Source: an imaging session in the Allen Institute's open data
# Inhibitory neurons in visual cortex tell a motionless grating from its twin

Turn a pattern of stripes through half a circle and the stripes run the same way as before. Only the positions of the black and white bars have changed. Inhibitory neurons in visual cortex are often thought to average over the cells around them, so they might be expected to miss such a detail, especially once the pattern has stood still for several seconds.

In this mouse, on its first day of training, they did not. Four to five seconds after a grating appeared, 62% of the inhibitory neurons in a column of primary visual cortex distinguished one pair of such twins, and 36% distinguished a second pair. For the first pair, their summed activity was almost the same for the two patterns, but different cells supplied it. Cells in the middle of the imaged column leaned towards one twin, and cells near the surface towards the other. The difference was modest while the mouse drank, grew as it ran again, and was still there after seven seconds.

## The cells and the experiment

Cortical inhibition comes from several families of interneurons. Parvalbumin (PV) cells inhibit the bodies of excitatory pyramidal neurons, and somatostatin (SST) cells inhibit their dendrites. Cells containing vasoactive intestinal peptide (VIP) mainly inhibit SST cells, which inhibit them in return. Layer 1, just under the surface, has further types, including neurogliaform cells. In this four-month-old male mouse, the calcium indicator jGCaMP8s was targeted to all these families at once. Any family name given below to a recorded cell is therefore a guess.

Eight planes, each 400 µm square, were imaged about 11 times a second at depths from 40 to 320 µm, roughly from layer 1 to the bottom of layer 2/3. They held 484 usable cell bodies, after the removal of 60 that appeared to be copies of a cell in another plane. Response sizes below are percentages of a cell's mean fluorescence during the task.

The 15-minute session is the first step in teaching a mouse to report visual changes (Groblewski et al., 2020). A static, full-screen grating turned by a right angle every 6 to 12 seconds, 120 times in all. A drop of water followed each turn by about 0.11 s, whatever the mouse did. The mouse ran in fits and starts for most of the session and slowed to drink.

The four gratings were labelled 0°, 90°, 180° and 270°. The 90° and 270° gratings are twins with the same orientation, as are 0° and 180°. The published protocol for the next training stage centres a black-white edge on the screen, which makes each twin the photographic negative of the other. I assume that geometry here, because the pictures themselves were not available.

## Most interneurons care where the bars are

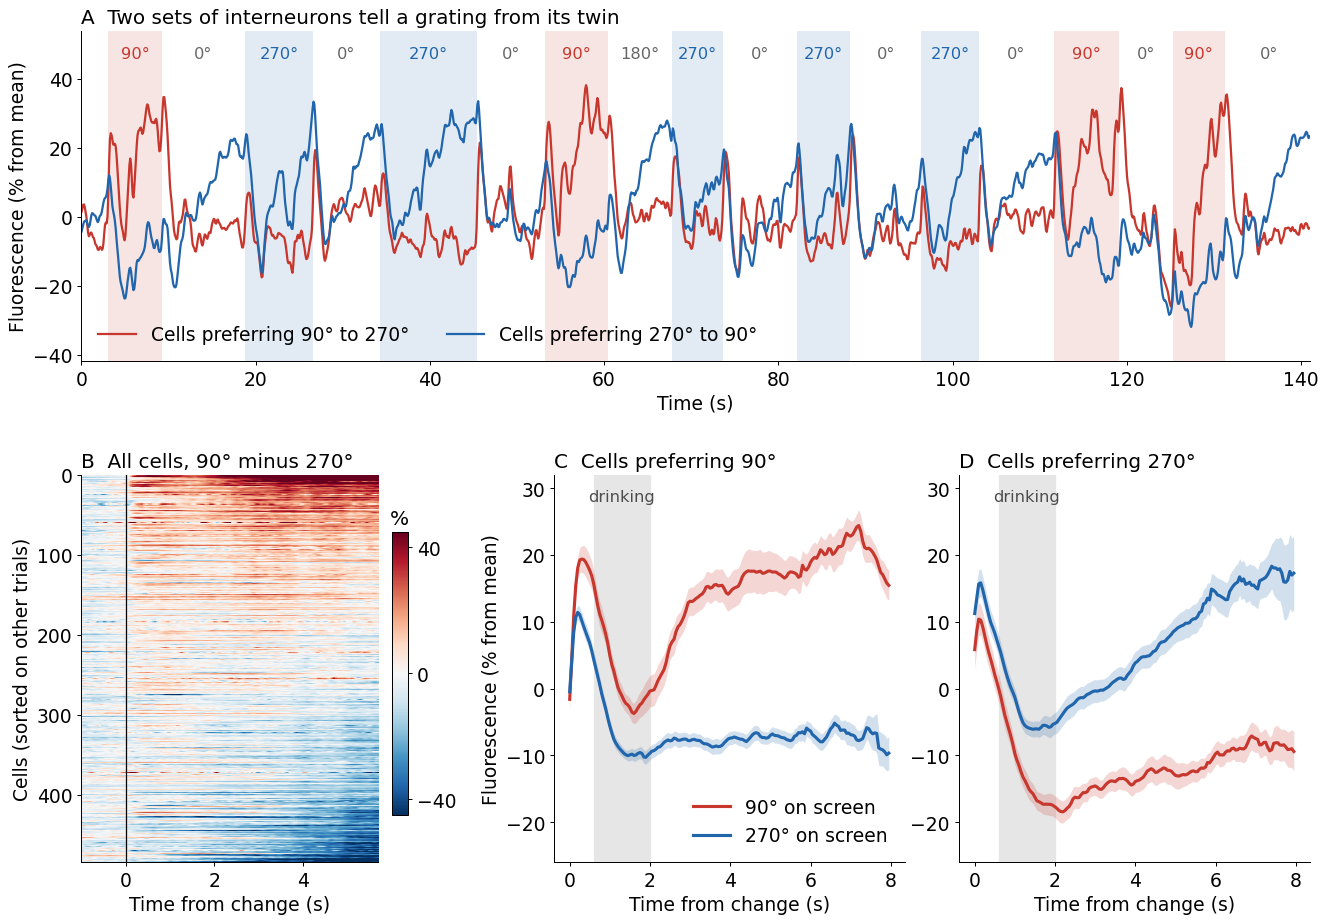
Between 3.5 and 5.5 s after a change, 299 of the 484 cells responded differently to the 90° and 270° gratings, allowing for running, licking and slow drift. Of these, 156 preferred 90° and 143 preferred 270°. Their median difference between twins was 18%, and in a tenth of them it exceeded 35%. Yet the population's average fluorescence differed by only 1%. The figure shows both sets on presentations that played no part in choosing them.

The other pair of twins, 0° and 180°, separated 176 cells (36%), and less evenly. About three quarters of them preferred 180°, on which the whole population was about 3% brighter. The pattern across all cells identified 90° against 270° on 59 of 60 held-out presentations, and 0° against 180° on 53 of 60.

Bar position mattered to at least as many cells as orientation did. Averaged over twins, 287 cells (59%) distinguished the two orientations, by a median of 11%, but only 37% of all cells also ranked both gratings of one orientation above both of the other. The 90° grating was the odd one out. The typical (root-mean-square) difference across cells was about 20% between it and each of the other three, its twin included, against 9 to 13% among those three.

Running does not explain these preferences, since the mouse ran at similar speeds for all four gratings, 7.2 to 7.7 cm/s. Nor does stray light from surrounding fibres, since accounting for each cell's own surround left 300 cells telling 90° from 270°. When the sequence of gratings was shifted against the activity, typically no cell was selective, and at worst 58 were.

The probable mechanism is ordinary receptive-field structure. Many excitatory neurons respond to light in one patch of the visual field and to dark in the next, so swapping the bars recruits a different set of them. An interneuron that samples those neurons unevenly inherits a preference. Other work shows that PV cells are most strongly connected with pyramidal cells that share their visual selectivity (Znamenskiy et al., 2024). The unequal sensitivity to the two pairs of twins could simply reflect where the bar edges fell. Eye movements may also contribute. The saccades of head-fixed mice are largely horizontal (Zahler et al., 2021), so they would blur the position of vertical bars more than that of horizontal ones. By the usual convention, 0° and 180° are the vertical pair.

## The signal outlasts the pause for water and grows with running

The cells did not stop reporting an unchanging picture. Across all of them, the typical difference between 90° and 270° was 11% at half a second and still 11% during drinking. It reached 20% at five seconds, and 23% at seven to eight seconds on the 21 presentations that lasted so long.

Some of that growth probably reflects the slow accumulation of calcium. Estimates of the underlying firing put the largest difference in the first half second. It then fell to about a third of that during drinking and recovered to a little over half. A sluggish indicator cannot produce such a fall and recovery, so the late signal reflects continuing activity.

The two sets of cells recovered differently. On their preferred grating, the 90° cells rebounded steeply between two and three seconds after the change. The 270° cells climbed steadily for about five seconds.

The difference was larger during running. Three to six seconds after a change, running raised the 90° cells by about 20% when their preferred grating was up, but by only about 10% on its twin. When the mouse was not running, the population's separation between 90° and 270° shrank to about two thirds of its running value, and that between 0° and 180° to about two fifths. These estimates rest on few pauses, many of them early in the session. Speed was also not the whole story: at matched speeds, the 90°/270° separation in fluorescence was still about twice as large at four to six seconds as during drinking.

Locomotion is known to increase the activity of PV, SST and VIP cells during visual stimulation (Pakan et al., 2016), and a running-related gain acting on a steady visual input would fit these results. So would small eye movements that keep refreshing the image on the retina. Without a record of eye position, the two cannot be separated.

## The fibres form a map that the cell bodies barely follow

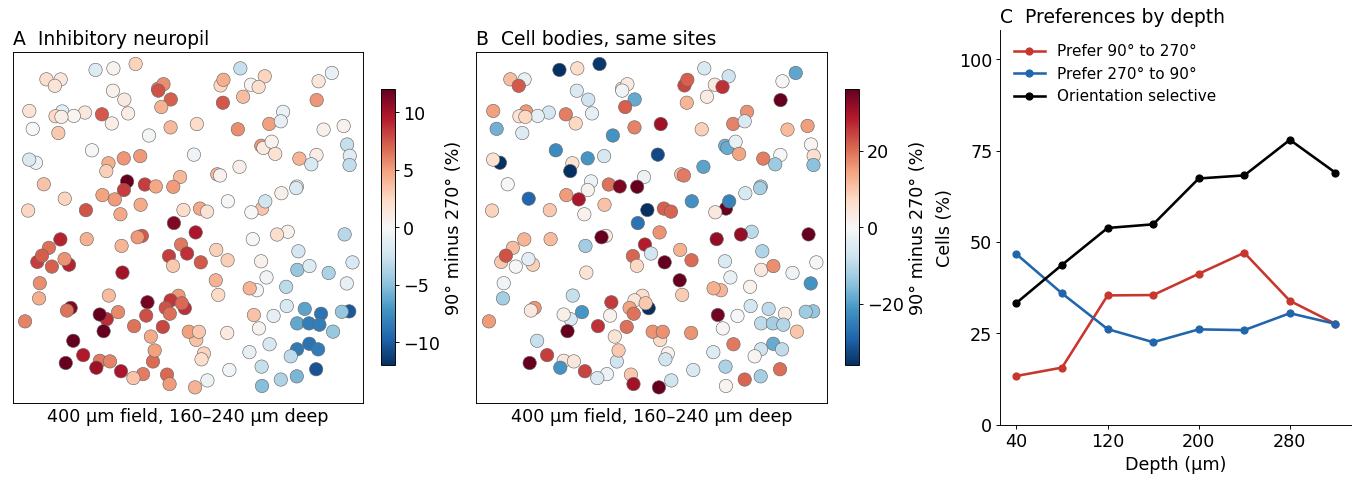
The neuropil, the mesh of labelled inhibitory axons and dendrites between the cell bodies, had preferences of its own, and these were laid out smoothly. Between 120 and 240 µm deep, a broad region favoured 90°, by about 9% in its strongest part, while one corner of the field favoured 270°, by about 5% on average. The same layout recurred across these depths. Sites within 50 µm of each other sideways, in planes imaged at separate moments, had preferences that correlated at 0.64. The 0°/180° pair left only a faint map.

For the cell bodies at those same sites, the correlation was only 0.04, and strongly opposed cells often sat side by side. Among selective neighbours less than 50 µm apart in one of these planes, 35% of pairs preferred opposite twins, against 48% expected by chance. Even that slight clustering disappeared once each cell's own surround was accounted for, so it may be light from the fibres.

The smooth layout is probably an imprint of the bars on the cortical map of visual space, although that map was not measured here. Neuropil averages over many cells and so reveals a weak shared bias. Each interneuron has a larger preference of its own, presumably set by its cell type and its particular inputs.

## Shallow cells lean the opposite way from deeper ones

At 200 to 240 µm, cells preferring 90° outnumbered those preferring 270° by 59 to 34. At 40 to 80 µm the balance was reversed, 16 to 44. In the deepest planes it was even, 36 to 34. No such reversal appeared for 0° and 180°. Orientation selectivity followed a simpler gradient, rising from 39% of cells in the top two planes to 74% in the bottom two, or from 27% to 55% counting only cells that favoured both twins of an orientation.

The shallow cells' preference for 270° is better described as being held down by 90°. The 44 cells sat 14% below their mean during that grating, and within about 4% of their mean during each of the other three. Deeper cells with the same preference also dipped on 90°, by 11%. The cells preferring 90° were nearly their mirror image: 15% above their mean on that grating and 2 to 7% below it on the rest. One of the four pictures thus pushed two sets of interneurons in opposite directions.

My guess is that the 90° grating happened to drive this patch of layer 2/3 especially well, and that the interneurons it recruited there inhibited those above and around them. SST cells would be suitable, because they respond strongly to large stimuli (Bugeon et al., 2022) and send axons towards the surface. One result does not support this. Across repeats of the same grating, with running accounted for, cells from the two sets fluctuated weakly together (mean correlation 0.07, against 0.12 within a set). Shared arousal could hide an antagonism, but the two sets may simply receive different excitation.

## Each change brings a short burst and a long trough

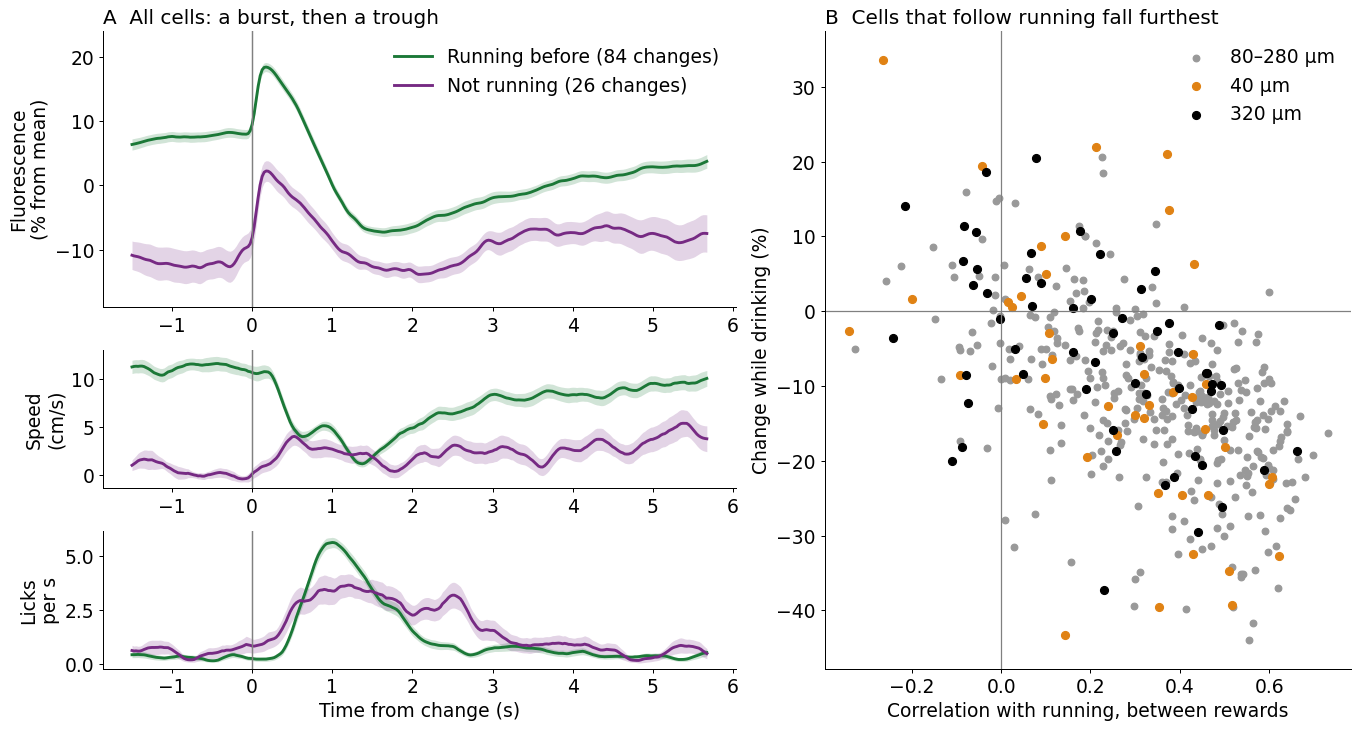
Whichever grating appeared, the population first responded together. The change excited 375 cells (77%) and suppressed 34. In every plane the burst reached half its height within about 40 to 90 ms, before the water was released, so its onset is visual. It peaked 11% above the preceding level at about 0.2 s.

By 0.8 s activity had dropped below its starting point, and at about 1.7 s it lay 12% beneath it. This trough involved 376 cells (78%) and took several seconds to fill. For most interneurons, the larger part of a rewarded trial was a loss of activity.

Much of that loss goes with the mouse breaking its run. Between rewards, 389 cells (80%) rose with running and only 13 fell. The median cell was 32% brighter during running than during complete stillness, with the middle 80% of cells ranging from 5% to 66%. Cells that followed running most closely fell furthest during drinking (rank correlation −0.56). On the 84 changes that found the mouse running, activity fell by 14%. On the 26 that found it not running, the mouse licked more slowly but for longer, and activity fell by less than 1%, perhaps because it was already near its floor. The burst survived on those trials and was somewhat larger, 13% against 9%.

The relation between speed and activity measured between rewards nevertheless predicted only about half of the trough. Adding licking raised this to roughly three quarters. The likely cause is a withdrawal of the excitatory and neuromodulatory drive that accompanies active movement, as the animal switches to drinking. Visual adaptation may supply the remainder.

A minority of 45 cells stayed brighter than their starting level during drinking. They barely followed running, and made up 23% of cells at 40 and 320 µm, against 6% in between. They also had large bursts, and in most the lingering brightness could be leftover calcium or an effect of subtracting the dimming neuropil. Only 11 stayed up without that subtraction, and seven of those lay in the top plane. Reward is known to activate most VIP cells during early learning (Szadai et al., 2022). None of these can be called reward cells, however, because every drop of water came with a new picture.

## The mouse changed its habits while the cells kept their preferences

Within the quarter of an hour, licking became tied to the change and its water. From the first 30 changes to the last 30, licking in the two seconds before a change fell from 0.75 to 0.12 licks per second. The middle half of first-lick times narrowed from 0.43–0.94 s to 0.57–0.71 s. Running speed before a change rose from 5 to 13 cm/s. The mouse may have been cued by the water delivery instead of the picture. Waning thirst could also have altered its licking, as could adjustment of the spout, which is one purpose of this session.

The interneurons' burst averaged 12% in the first quarter and 10% in the last, with no reliable trend. Of 137 cells that distinguished 90° from 270° in the first half of the session, 136 leaned the same way in the second. The population patterns from the first half correctly identified all 60 gratings in the second.

The preferences did strengthen as the mouse ran more. The typical difference between 90° and 270° grew from 15% in the first quarter to 26% in the last, but only from 21% to 24% at matched speeds. Their pattern also drifted a little, correlating at 0.73 to 0.77 between successive quarters but at 0.58 between the first and last. Faster running or a slight shift in focus could account for that. Preferences this stable probably come from wiring that existed before training began, and nothing here requires the reward to have altered it.

## When the gratings end, different cells take over

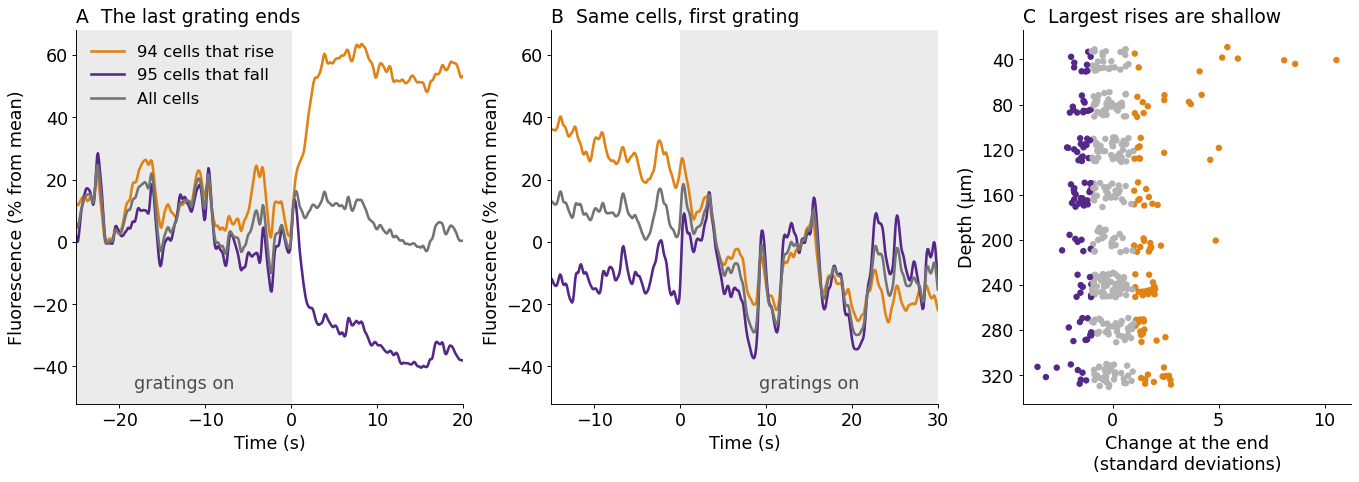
Imaging continued for 20 s after the last grating, presumably with a blank screen. The population's activity sagged over this period but on average was within 1% of its level between rewards late in the task. The cells supplying it changed within a few seconds. Ninety-four cells rose, and 95 fell, by more than one standard deviation of their activity during the task. The median rise was 34% and the median fall 35%, both measured from the cell's preceding level. In comparable stretches of the task, typically 11 cells moved that far. Some stretches shifted more than a hundred in one direction, but none moved more than 25 each way.

The cells that fell were those the gratings had been driving, and 91% of them had a burst at each change. The cells that rose had much weaker bursts. Thirteen rose by more than three standard deviations, roughly doubling their fluorescence and reaching a level they seldom approached during the task. Seven of them lay in the top plane, which held only 9% of all cells, and twelve lay within 120 µm of the surface.

This happened once, and the mouse sped up to 24 cm/s at the same time. However, a cell's sensitivity to running did not predict its change (rank correlation near zero). The period before the first grating, when the mouse averaged only 3 cm/s, gives a separate check. Cells that rose after the task had also tended to be more active before it, and cells that fell had been less active (rank correlation 0.50 across all cells).

The gratings therefore seem to have held some interneurons down for the entire 15 minutes. Other work offers two candidates. VIP cells are suppressed by high-contrast gratings (Millman et al., 2020), and cells of the Sncg family are increasingly suppressed as stimuli get larger (Bugeon et al., 2022). Release from visually driven inhibition is a plausible cause of the rise, though a change in screen brightness cannot be excluded.

## What this suggests about the circuit

In this one column of one mouse, once the brief visual burst had passed, behaviour largely set how much inhibitory activity there was, and the picture largely set which cells supplied it. Starting to run or stopping to drink moved about four fifths of the interneurons in the same direction. Swapping 90° for 270°, or removing the grating, moved similar numbers up and down and left the total almost unchanged. Even the more one-sided difference between 0° and 180° shifted the total by only about 3%.

Because different interneurons contact different targets, an unchanged total need not mean an unchanged effect. A motionless image could keep directing inhibition to particular pyramidal cells, or to particular parts of them, for as long as it is in view. Testing that would require knowing the types of these cells and recording their targets alongside them.

